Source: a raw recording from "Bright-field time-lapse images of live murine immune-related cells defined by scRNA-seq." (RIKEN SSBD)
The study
The depositors filmed single live mouse cells, isolated each with an automated cell picker and assigned its type by single-cell RNA sequencing. One set covers three cell lines (T cell, leukemia, hematopoietic progenitor), the other primary blood CD4+ T, CD8+ T and B cells.

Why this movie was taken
It is one of many recordings in a collection pairing live-cell images with sequencing-defined types, not chosen for any event. It shows one cell of the T cell line, from a mixture of the three lines (mixture inferred from the file name). Greyscale bright field, Nikon Ti2-E, 20x objective, one focal plane; no fluorescent marker, so brightness is optical contrast and depends on focus. 30 frames, 1 min apart, 0 to 29 min. The field is a 32 x 32 µm crop, enlarged 4x from 100 x 100 px (0.08 µm per pixel as shown), so fine detail is interpolated; contrast is fixed. The crop appears re-centred on the cell in each frame (inferred), so travel cannot be read. Any other cell in view is of unknown type. No treatment or control is recorded; medium, temperature and substrate are unknown.

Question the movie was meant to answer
What do the outline, surface and internal texture of this cell look like, and do they change or stay the same over 29 min?

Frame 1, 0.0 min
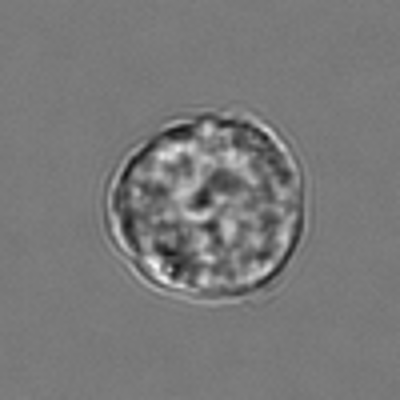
This is a single cell from a mouse T cell line, a proliferating relative of the lymphocyte. In such cells a large nucleus usually fills most of the volume, leaving a thin shell of cytoplasm with mitochondria, vesicles and sometimes lipid droplets. Beneath the membrane, an actomyosin cortex holds an unattached cell round through tension. Where the cortex weakens or actin polymerises locally, the surface can bulge, ruffle or extend a protrusion, often within a minute. The recording applies no known stimulus; it asks how much outline and interior vary at rest, beside a sequencing-defined identity.

The cell now looks rounded and unpolarised, about 15 µm across, large for a resting lymphocyte but plausible for a cycling line. Its continuous, sharply bounded margin suggests an intact membrane, and it shows no leading edge or uropod. The contour is not a perfect circle: low, broad bulges on one flank and a small indentation at the top suggest slightly uneven cortical tension or gentle ruffling. The mottled interior reflects differences in refractive index and focus. The dark, elongated central patch could be a nucleolus or a nuclear fold, but no nuclear boundary is clear. The compact, highly refractile spots near the lower left margin are probably vesicles or lipid droplets crowded into peripheral cytoplasm.

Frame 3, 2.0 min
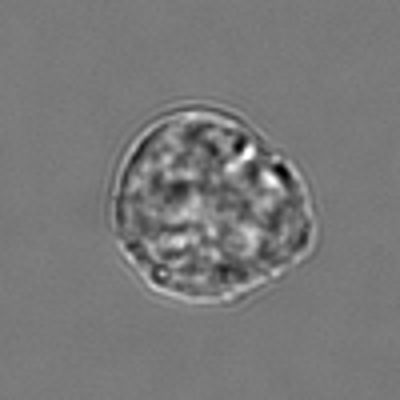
The cell is remodelling its surface on one side and losing its near-round symmetry within two minutes. A narrow infolding appears at the upper right margin by 1 min. By 2 min this flank has a broad indentation beside a blunt, angular lobe, while the opposite margin stays smoothly curved. Local actomyosin contraction next to a weaker or actin-pushed patch of cortex would probably produce this pairing. A bleb or ruffle seen partly from above is also possible. The strongly refractile pairs beside the indentation are probably membrane folds or trapped fluid bending light, rather than new organelles.

The interior keeps its central dark patch at 1 min, but the pattern is rearranged by 2 min. The cell may have rolled or shifted in focus as it deformed, so some of the apparent shape change could be a new view. One ring-like granule at the lower left is probably the vesicle or droplet noted earlier. The margin remains continuous, with no sign of lysis.

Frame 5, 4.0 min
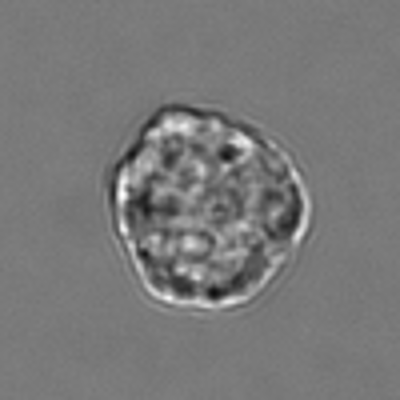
The cell moves its surface activity around the cortex instead of settling into one stable front. By 3 min the angular lobe has become a broad, smooth bulge. Its interior lacks the granular texture of the cell body, and a pale arc marks it off. This suggests organelle-poor cytoplasm filling a bleb or a broad actin-driven lobe. By 4 min the bulge has largely merged back into a rounder contour, while the upper left margin has become angular and scalloped. In other cells, blebs fill with pressure-driven cytoplasm and retract within a minute or two as actomyosin reassembles beneath the membrane. That timing fits, but rolling or a focus change could contribute.

The indentation smooths out, and its strongly refractile pairs are lost by 3 min, supporting transient folds, although a similar pair lies near that flank at 4 min. An oval body with a dark rim persists in the lower left interior from 3 to 4 min, probably a vacuole or organelle cluster. The cell margin stays continuous.

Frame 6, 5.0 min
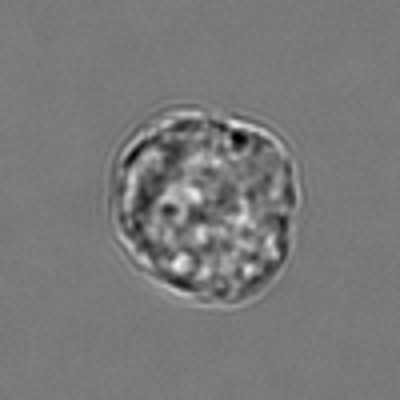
The cell rounds up where it was most angular a minute ago and dents elsewhere, so its cortex is still being remodelled without a lasting front. The scalloped upper left margin is now a smooth arc, which fits cortical tension pulling a ruffle or small bleb back in. The right flank now has a shallow notch below a rounded shoulder, and the lower left side has flattened. Overall size barely changes, so cytoplasm is probably being redistributed rather than gained or lost.

A compact, strongly refractile spot near the upper right margin probably persists from 4 min, now closer to the edge. If so, that pair is better explained by a droplet or dense vesicle than by the transient fold I favoured earlier. The oval body is no longer recognisable, and a dark spot with a pale surround lies left of centre. Rolling or a focal shift could explain this as readily as organelle movement.

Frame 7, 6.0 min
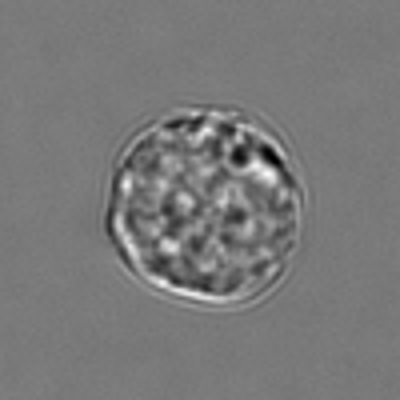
The cell relaxes back toward a near-circular outline: the notch on its right flank has filled out within a minute. A short-lived notch fits a local, reversible imbalance in cortical tension better than a stable contractile furrow, and the cell still has no front or rear. The lower left side keeps its flattened arc, so rounding is incomplete.

The compact dark body near the upper right margin is still recognisable, now slightly deeper in the cell. Its persistence strengthens the case for a droplet or dense vesicle. Beside it, a new elongated, strongly refractile pair follows the margin, probably a membrane fold or ruffle, though a second inclusion coming into focus is possible.

The dark spot with a pale surround left of centre is no longer clear, and the granules toward the lower margin are less conspicuous. With the edge contrast also altered at lower left, a small roll or focus shift probably contributes, so this is weak evidence for organelle transport.

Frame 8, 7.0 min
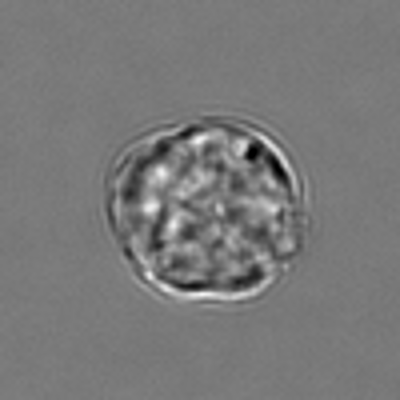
The cell breaks its brief rounding and deforms at several places at once, so the near-circular outline at 6 min was a pause rather than a settled state. The upper left flank swells into a shallow, smooth bulge, with a dark, scalloped band separating its pale rim from the granular body. This resembles the organelle-poor lobe at 3 min and is probably a broad bleb or thin actin-driven lobe; the band could be the edge of the granular cytoplasm or a fold. On the lower right, a notch sets off a small, weakly outlined lobe, while the underside flattens and dents slightly. Scattered activity like this fits uneven cortical tension without stable polarity.

The compact dark body persists near the upper right margin, again closer to the edge, supporting a droplet or dense vesicle. The dark streak along the margin also remains, though its pale partner has faded, so a fold there would have to last at least a minute. The altered central texture again allows for some rolling or focus shift.

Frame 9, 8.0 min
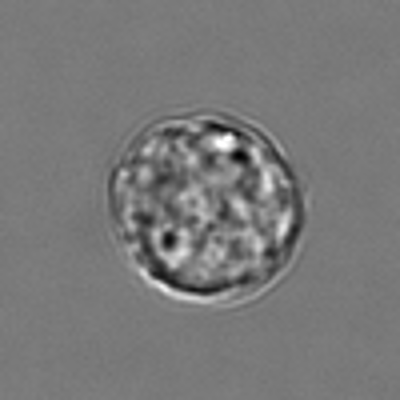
The cell pulls back into a nearly round outline within a minute, its second rounding after the one at 6 min. The lower right notch and small lobe are replaced by a smooth arc, the dented underside fills out, and the broad upper left bulge largely merges into the body, leaving a slight step on the left flank. Diameter hardly changes, so cortical tension is probably redistributing cytoplasm and surface rather than changing volume. Repeated deformation and recovery within about a minute fits transient blebs or ruffles on an otherwise intact cortex.

The compact dark body near the upper right margin persists but sits deeper, beside a brighter partner, while the streak along that margin is lost, as expected if it was a fold. A dark spot with a pale surround appears at lower left. It may be the inclusion seen at 5 min returning to focus, which would favour rolling or focal shift over formation of a new vesicle.

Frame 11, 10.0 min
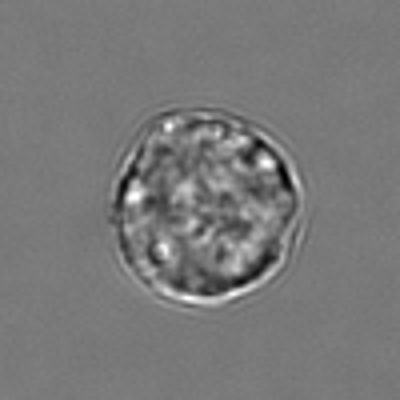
The cell keeps deforming locally rather than as a whole: at 9 min it is about 16 by 15 µm, no more elongated than in several earlier minutes, but its left end has become scalloped. There a pale arc separates a smoother strip from the granular body. This is probably another organelle-poor bleb or broad ruffle, with cortical tension recovering as it is drawn in. By 10 min the left end is smooth again, but the upper left flank is flattened and the lower right has a shallow notch with a faint second outline, perhaps a thin lobe or fold. Activity has moved to another flank, again without a stable front.

The lower left inclusion, dark with a pale surround at 8 min, is indistinct at 9 min; at 10 min a bright-centred, dark-rimmed body lies there. If it is the same droplet or vesicle, the reversal fits a change in depth. The rimmed body at 4 min and dark spot at 5 min may therefore have been one inclusion, rather than separate structures.

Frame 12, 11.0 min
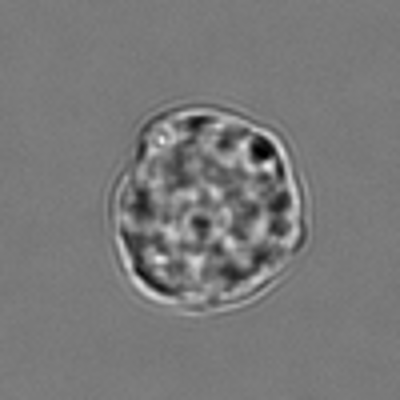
The cell shifts its surface activity again, smoothing one dent while forming another, so the cortex still has no lasting front. The lower right notch seen at 10 min fills out into a flatter flank, leaving a small, low bump just above it. The upper left flank, flattened a minute ago, swells into a rounded shoulder with a sharp step beneath it. A patch of weakened cortex yielding to internal pressure, or local actin growth, could raise this shoulder; the step could be its neck or a fold. Overall size is nearly unchanged, again favouring redistribution of cytoplasm.

The inclusion near the upper right margin now looks larger and darker, about 2 µm across, and several rounded dark spots appear along the right side and centre. The lower left body keeps a bright centre but loses its crisp rim. Such simultaneous changes more likely reflect rolling or a focal shift than rapid growth of droplets or vesicles.

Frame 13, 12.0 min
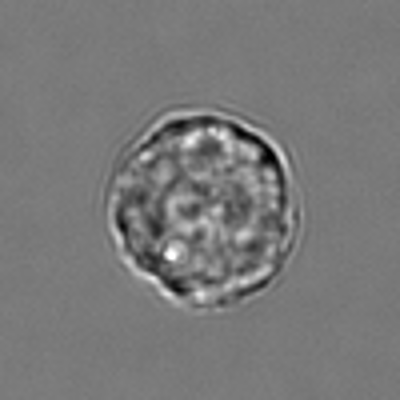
The cell draws in its upper left shoulder within a minute and indents at the lower left, so the imbalance in its cortex has moved again without producing a front. The step beneath the shoulder is replaced by a smooth, slanting flank. This fits retraction of a bleb or ruffle as actomyosin tension recovers, although a small roll could also hide the step. The new shallow dent at lower left probably marks local contraction or a fold beside a slightly bulging underside. On the lower right, a faint outer contour runs outside the granular body, perhaps a thin, organelle-poor lobe. Overall size is nearly unchanged.

The large dark inclusion at upper right is no longer distinct from a dark band under the margin, and the rounded spots on the right flank are lost. The lower left body is now a brilliant point with a pale halo, probably a droplet or vesicle acting as a tiny lens. This simultaneous reversal strengthens the case for rolling or focal shift over droplet growth at 11 min.

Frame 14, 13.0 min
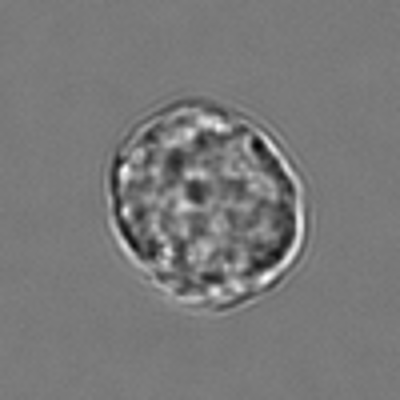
The cell smooths its lower left dent and flattens its upper right flank, and the body stretches slightly at right angles to that flank, to about 17 by 15 µm. The upper left margin moves out by roughly half a micrometre as the upper right one moves in, so cytoplasm has probably been squeezed from one flank toward the other as tension changed. Activity thus moves again within a minute and still establishes no front. The straighter upper right margin meets the right side at a blunt angle, although a tilted view could contribute. On the lower right, where a faint contour lay outside the granular body, textured cytoplasm now reaches a single strong margin. If that contour was a thin lobe, cytoplasm may have flowed into it; a fold coming into focus is also possible. A smoother strip remains beneath the upper left rim.

A compact dark body is distinct again near the upper right margin, supporting a persistent droplet or vesicle. The brilliant lower left point gives way to a few weaker spots, probably a depth change rather than loss of a droplet. A dark patch near the centre is clearer, possibly a nucleolus, but no nuclear boundary confirms this.

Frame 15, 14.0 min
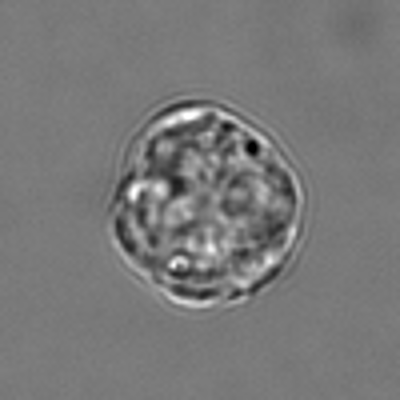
The cell dents its left side within a minute and shows a granule-poor rim around its upper left flank. The margin there does not advance: it lies slightly inside its 13 min position, and the greatest bulge is at the top. The granular body seems to have drawn back from the membrane, ending at a dark, angular border, with a pale strip outside it running from the top to a step above the left-hand dent. Local cortical contraction could fold the side inward and push granules away, leaving clear cytoplasm beneath the membrane; a shallow bleb or ruffle that filled the bulge a minute ago is also possible, as is a tilted view. The strip resembles the granule-poor zones at 3 and 7 min. Strongly refractile bodies beside the step are probably folds at the dent or vesicles nearby. A narrow strip also separates the granules from the lower margin.

The upper right inclusion is now a crisp dark sphere about 1.2 µm across, while the lower left one is bright-centred. Their opposite contrast suggests different depths or contents. The central dark patch is no longer clear, weakening its reading as a nucleolus; a faint ring right of centre remains unidentified.

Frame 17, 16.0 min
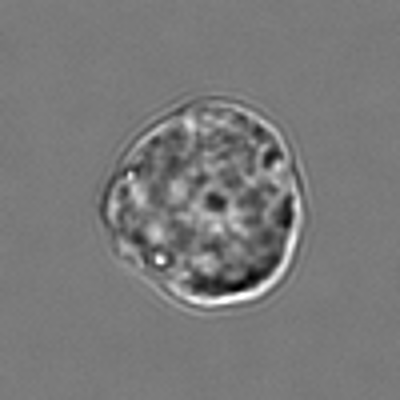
The cell loses the granule-poor rim of its upper left flank within a minute and becomes mildly asymmetric, tapering to a blunt left corner that persists from 15 to 16 min. The flank that carried the pale strip at 14 min is nearly straight by 16 min and granules reach its margin, which fits a shallow bleb or ruffle retracted by recovering actomyosin tension, or cytoplasm flowing back beneath the membrane. A notch with a bright fold appears on the underside at 15 min and is gone by 16 min, leaving a flattened lower left flank with a small, thin flap. The lower right margin is smooth and rounded, with a dark crescent beneath it, perhaps granule-poor cytoplasm filling a broad bulge or a steeper edge bending light. This could be the start of polarity, but two frames without measurable travel cannot separate that from passing tension.

The lower left inclusion fades at 15 min and returns as a brilliant point, again suggesting changing depth. A compact dark spot is now clear near the centre, possibly a nucleolus or a droplet.

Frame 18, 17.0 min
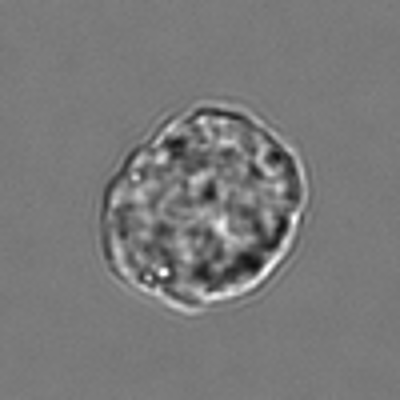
The cell loses its blunt left corner within a minute and stretches as a whole, becoming an oblique oval of about 17 by 14.5 µm, its most elongated shape so far. The lower left flank fills out while the nearly straight upper left and lower right flanks face each other across the short axis. The taper at 15 to 16 min was therefore probably passing tension rather than the start of polarity; contraction across the short axis has probably squeezed cytoplasm toward the two ends, since overall size stays similar. The upper left flank becomes scalloped into low bumps, a small step marks the right flank, and a small, smooth lobe overlaps the underside, probably shallow blebs or ruffles.

The dark crescent inside the lower right margin breaks into patches, which suits a changing edge slope or focus better than a stable band of granule-poor cytoplasm. The brilliant lower left inclusion persists, now with a smaller bright neighbour, more likely a second droplet or vesicle coming into focus than one dividing. The upper right inclusion also persists, while the central dark spot is smaller and narrower and still unidentified.

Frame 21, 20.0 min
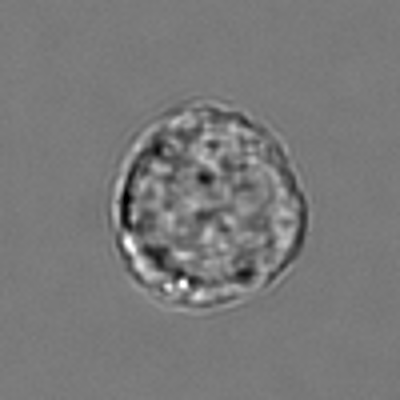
The cell stretches further, then rounds up more slowly than after its earlier local deformations. At 18 min it is an oval of about 17.5 by 14 µm, with a scalloped, indented left flank and a straightened lower right side, its long axis turned from oblique toward upright since 17 min. The left flank smooths by 19 min, but the body is still nearly as long and becomes round only at 20 min, so the elongation has lasted about three frames. Uneven cortical contraction probably squeezed cytoplasm along one axis before tension evened out, though tilting could contribute. By 20 min the cell has a blunt right-hand angle and a pale strip beneath its lower left margin, probably another shallow bleb or ruffle.

The upper right inclusion is a crisp sphere at 18 min, lies beside a bright fold-like streak at 19 min, and is unrecognisable at 20 min. The lower left bright pair is nearer the underside, its weaker member having faded at 18 min and returned, which supports changing depth. A central ring at 18 min, about 2.5 µm across, lies within about 1 µm of the dark spot seen at 17 min and of a dark body at 19 min; a dark spot is still clear, somewhat higher, at 20 min. One dense body passing through focus, perhaps a nucleolus, could explain all four.

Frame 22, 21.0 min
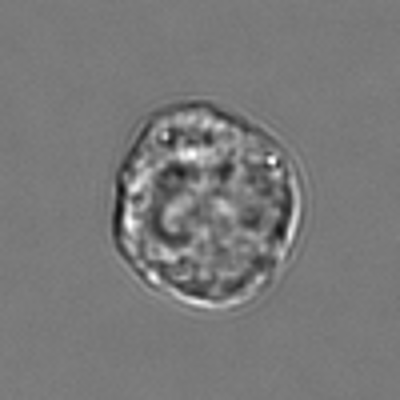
The cell reorganises its visible interior within one minute while its size barely changes, and a rocking or shift in depth explains this better than a turn in the plane of view: the granule pattern does not line up with that of 20 min at any in-plane angle. The brilliant pair near the underside is gone, but a faint ring remains about where it lay, as a droplet slightly out of focus would leave. A bright spot with a weaker neighbour now lies under the upper right margin and is probably another inclusion coming into focus. The bright and dark sides of the margin also swap between flanks, as expected if one side rises while the other sinks; similar swaps accompanied the changes at 10 and 18 min.

The blunt right-hand angle has smoothed, while the left side is now faceted and the upper right flank flattened. Some of this may be the same surface seen from a new side, although uneven cortical tension could add to it. A dark C-shaped band about 5 µm long now curves around paler material left of centre. It may be a nuclear fold or part of a nuclear edge, but its sudden appearance favours a new optical section over a newly formed structure.

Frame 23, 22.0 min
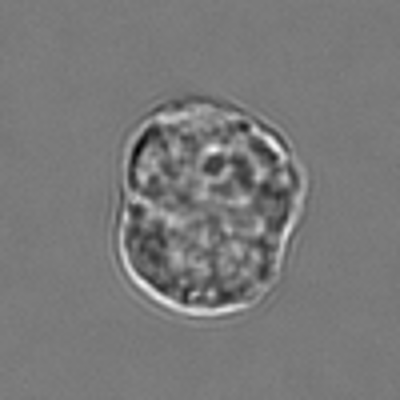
The cell pinches on two flanks at once, lengthening to about 17.5 by 14.5 µm, so its tension imbalance now spans the body. A cleft on the left flank continues inward as a bright fold, and the right flank turns concave beneath a swollen shoulder. Contraction of cortical actomyosin around the middle could create this waist, though two unrelated folds or a tilt are possible. An early division furrow would also look like this, but the waist is shallow and no separated chromosomes are visible, so one frame cannot support division. A smoother, granule-poor cap at the top probably marks another shallow bleb or ruffle.

The dark C-shaped band is lost, consistent with a passing optical section. A dark body nearly 2 µm across with a pale surround lies in the upper half, perhaps a nucleolus or vacuole; it could be the central dark spot of 20 min, about 1.3 µm away. A bright pair is again near the underside, as at 20 min, which fits a brief loss of focus at 21 min rather than a roll that carried the pair to another flank.

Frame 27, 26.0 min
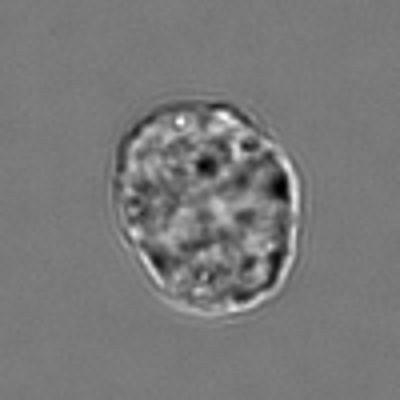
The cell releases its waist by 23 min instead of deepening it, so the pinch at 22 min was a passing contraction or fold rather than a division furrow. The right flank is drawn into a blunt point at 23 min, softens at 24 min and is angular again at 25 min, when the underside becomes ragged and scalloped. The body itself stretches again by 24 min and stays about 17 by 14 to 14.5 µm at 25 min; by 26 min the ragged edge has smoothed, leaving a cleaner oval of about 17.5 by 14 µm with a flattened lower left flank. The long axis stays within about 25° of its direction at 22 min, so the tension imbalance may be less random than the shifting edge suggests. The return of the corner suggests a recurrent imbalance in cortical tension there, and the ragged edge was probably small ruffles or blebs drawn back in within a minute.

A dark body stays in nearly the same place in the upper half, blurring at 24 to 25 min and sharp at 26 min. It is probably a nucleolus or dense inclusion, and its steadiness argues against a large roll during this interval. Refractile inclusions lie near both the top and underside at 26 min, which supports several inclusions passing in and out of focus, as probably happened at 21 min.

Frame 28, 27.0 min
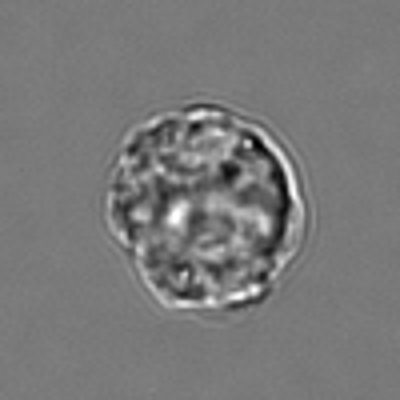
The cell shortens toward a rounder outline, about 16 by 15 µm, while several small patches of its surface lift or fold at once. On the right flank, a smooth crescent about 5 µm long and 1 µm deep now lies outside a dark band bordering the granular body. This is probably a shallow bleb or thin actin-driven lobe that organelles have not entered. The left flank bulges above a sharp notch, and a small flap overlaps the lower right underside. Such scattered activity again fits uneven cortical tension without a stable front.

The dark body in the upper half shifts nearly 2 µm to the right, while a bright-centred body near the underside shifts about 1.5 µm to the left. The interior as a whole also lines up best with that of 26 min after a clockwise turn of roughly 20°, so a modest in-plane turn of the cell or its contents is the likeliest reading, with internal shear as the alternative; re-centring could not move the two bodies in opposite directions. A dark inclusion at the upper right now appears as a bright point; if it is the same body it has changed depth but hardly turned, so the motion was not fully rigid. The bright patch left of centre is unidentified, possibly a fold or newly focused inclusion.

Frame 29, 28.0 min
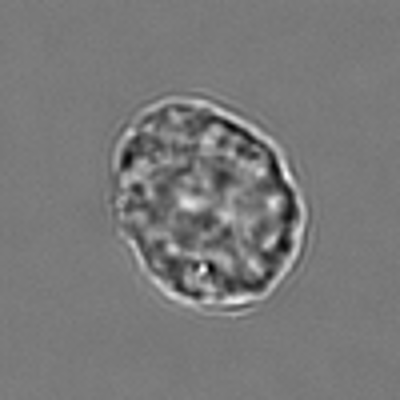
The cell draws in its small surface irregularities but stretches as a whole, becoming an oval of roughly 18 by 14 µm within a minute. On the right flank, the granule-free crescent narrows until the dark band lies close to a single margin, which fits a shallow bleb or lobe retracting or being filled by cytoplasm. The left notch softens into a shallow concavity, and the underside flap leaves only a thin outer contour. The flattened upper right and lower left flanks face each other across the short axis, so uneven cortical tension is probably squeezing cytoplasm lengthwise, though tilting could contribute.

The bright-centred body near the underside moves back about 1.5 µm to the right, while the dark body above blurs and shifts by less than 1 µm. The interior shows no clear matching turn this time, so the probable turn at 27 min is not simply reversed; local internal shear or changes in depth better explain how the two bodies now move. The bright patch left of centre probably persists, dimmer and reoriented, and remains unidentified.

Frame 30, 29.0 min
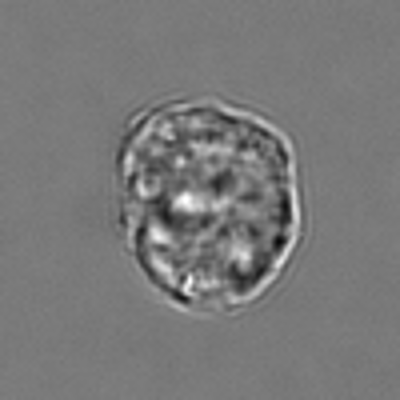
The cell redirects its elongation within a minute instead of recovering a round shape: it remains about 17 by 14.5 µm, but its long axis swings by about 15 to 20°, from oblique to nearly vertical in the view. The two flattened flanks of 28 min fill out, while the right and lower right sides straighten and meet at a blunt angle. The granules keep nearly the same orientation as the outline swings, so shifting cortical tension that redistributes cytoplasm explains the change better than a turn of the whole cell. A thin second contour now lies outside the granular body along the left and upper left flanks, probably a shallow bleb, ruffle or fold.

The dark body in the upper half sharpens almost in place, and the bright patch left of centre brightens, so the latter has lasted three frames and is unlikely to be a brief fold. The bright-centred body near the underside shifts about 1.5 µm toward the lower left margin, so it again moves without the rest of the interior.

Over 29 min, outline and texture vary from minute to minute, while projected area stays within about 6% of its mean. Clear elongation appears only from 17 min and usually along a similar axis, but no lasting front, division or lysis is visible.

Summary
This T-line cell behaves as a tense, fluid-filled body whose actomyosin cortex probably balances internal pressure. Where the cortex weakens or actin pushes, the surface can bulge; restored tension draws it back. The cell begins nearly round, about 15 µm across (0 min). It then dents, folds and shows granule-poor lobes or rims that usually change within a minute or two (3, 7 and 14 min), with rounder pauses at 6, 8 and 20 min. In other cells blebs swell in 10 to 30 s and retract over 1 to 2 min (PMC4632591), so the timing fits, but one frame a minute cannot follow a single bleb. A blunt corner at 15 to 16 min is gone by 17 min, and a waist at 22 min releases by 23 min, so neither becomes lasting polarity or division. Whole-body stretching begins at 17 min: the cell is clearly oval at 17 to 19, 22, 24 to 26 and 28 to 29 min, reaching about 18 by 14 µm at 28 min and ending at about 17 by 14.5 µm. Refractile inclusions, probably droplets or vesicles, appear, fade and shift as the cell deforms, rocks or changes focus. The margin stays continuous, with no visible lysis.

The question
The movie answers this partly. The outline is clear and changeable: nearly round at 0 min, notched and lobed at 7 min, blunt-angled at 13 min, faceted at 21 min and elongated at 29 min. The surface carries transient folds, bulges and thin outer contours, while projected area stays within about 6% of its mean. The interior remains mottled and granular, but its pattern rearranges from minute to minute, as in the dark C-shaped band seen at 21 min and lost by 22 min. A few bodies are steadier: a dark one recurs near the upper right margin from 4 to 19 min and another in the upper half from 22 to 26 min, so the cell probably does not roll far in those periods. A single unlabelled focal plane cannot otherwise separate organelle movement from rocking or focus change, or identify the nucleus, and re-centring hides travel. One cell cannot show what is typical of the line.

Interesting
1. Granule-poor lobes or rims recur on the left or upper left flank (7, 9 and 14 min). This could mark a persistently weak cortical patch, or a flank from which granules are repeatedly excluded, since at 14 min the margin itself had not advanced. Confidence is moderate that they recur and low to moderate that the patch is the same: the recurring upper right inclusion argues against a large roll. Imaging membrane and F-actin together in 3D, with myosin II or Arp2/3 inhibition, would help separate blebs from actin-driven lobes.

2. Elongation is confined to the second half: length exceeds width by more than 15% in nine of the last 13 frames and in none of the first 17, and from 18 min the long axis of the oval frames stays within about 25° of one direction. The cell could be starting to polarise, adhering or responding to imaging stress; tilt is another explanation. Two other cells of the same line reach similar elongation without the same late rise, so the shape itself is not unusual. Confidence is high for the change in this cell, low for its cause. Longer recordings of many cells with stage coordinates, varied light dose and a substrate contact assay would test this.

3. The interior probably turns by about 20° between 26 and 27 min, but over the next two minutes a bright-centred body moves about 1.5 µm per minute without a matching turn, and the outline swings at 29 min while the granules do not. This could reflect a cortex that reshapes independently of the contents, cytoplasmic shear or organelle transport. Confidence is low to moderate, since focus can mimic movement. Fast z-stacks with nuclear, lipid-droplet and lysosome dyes, with and without microtubule disruption, would test it.

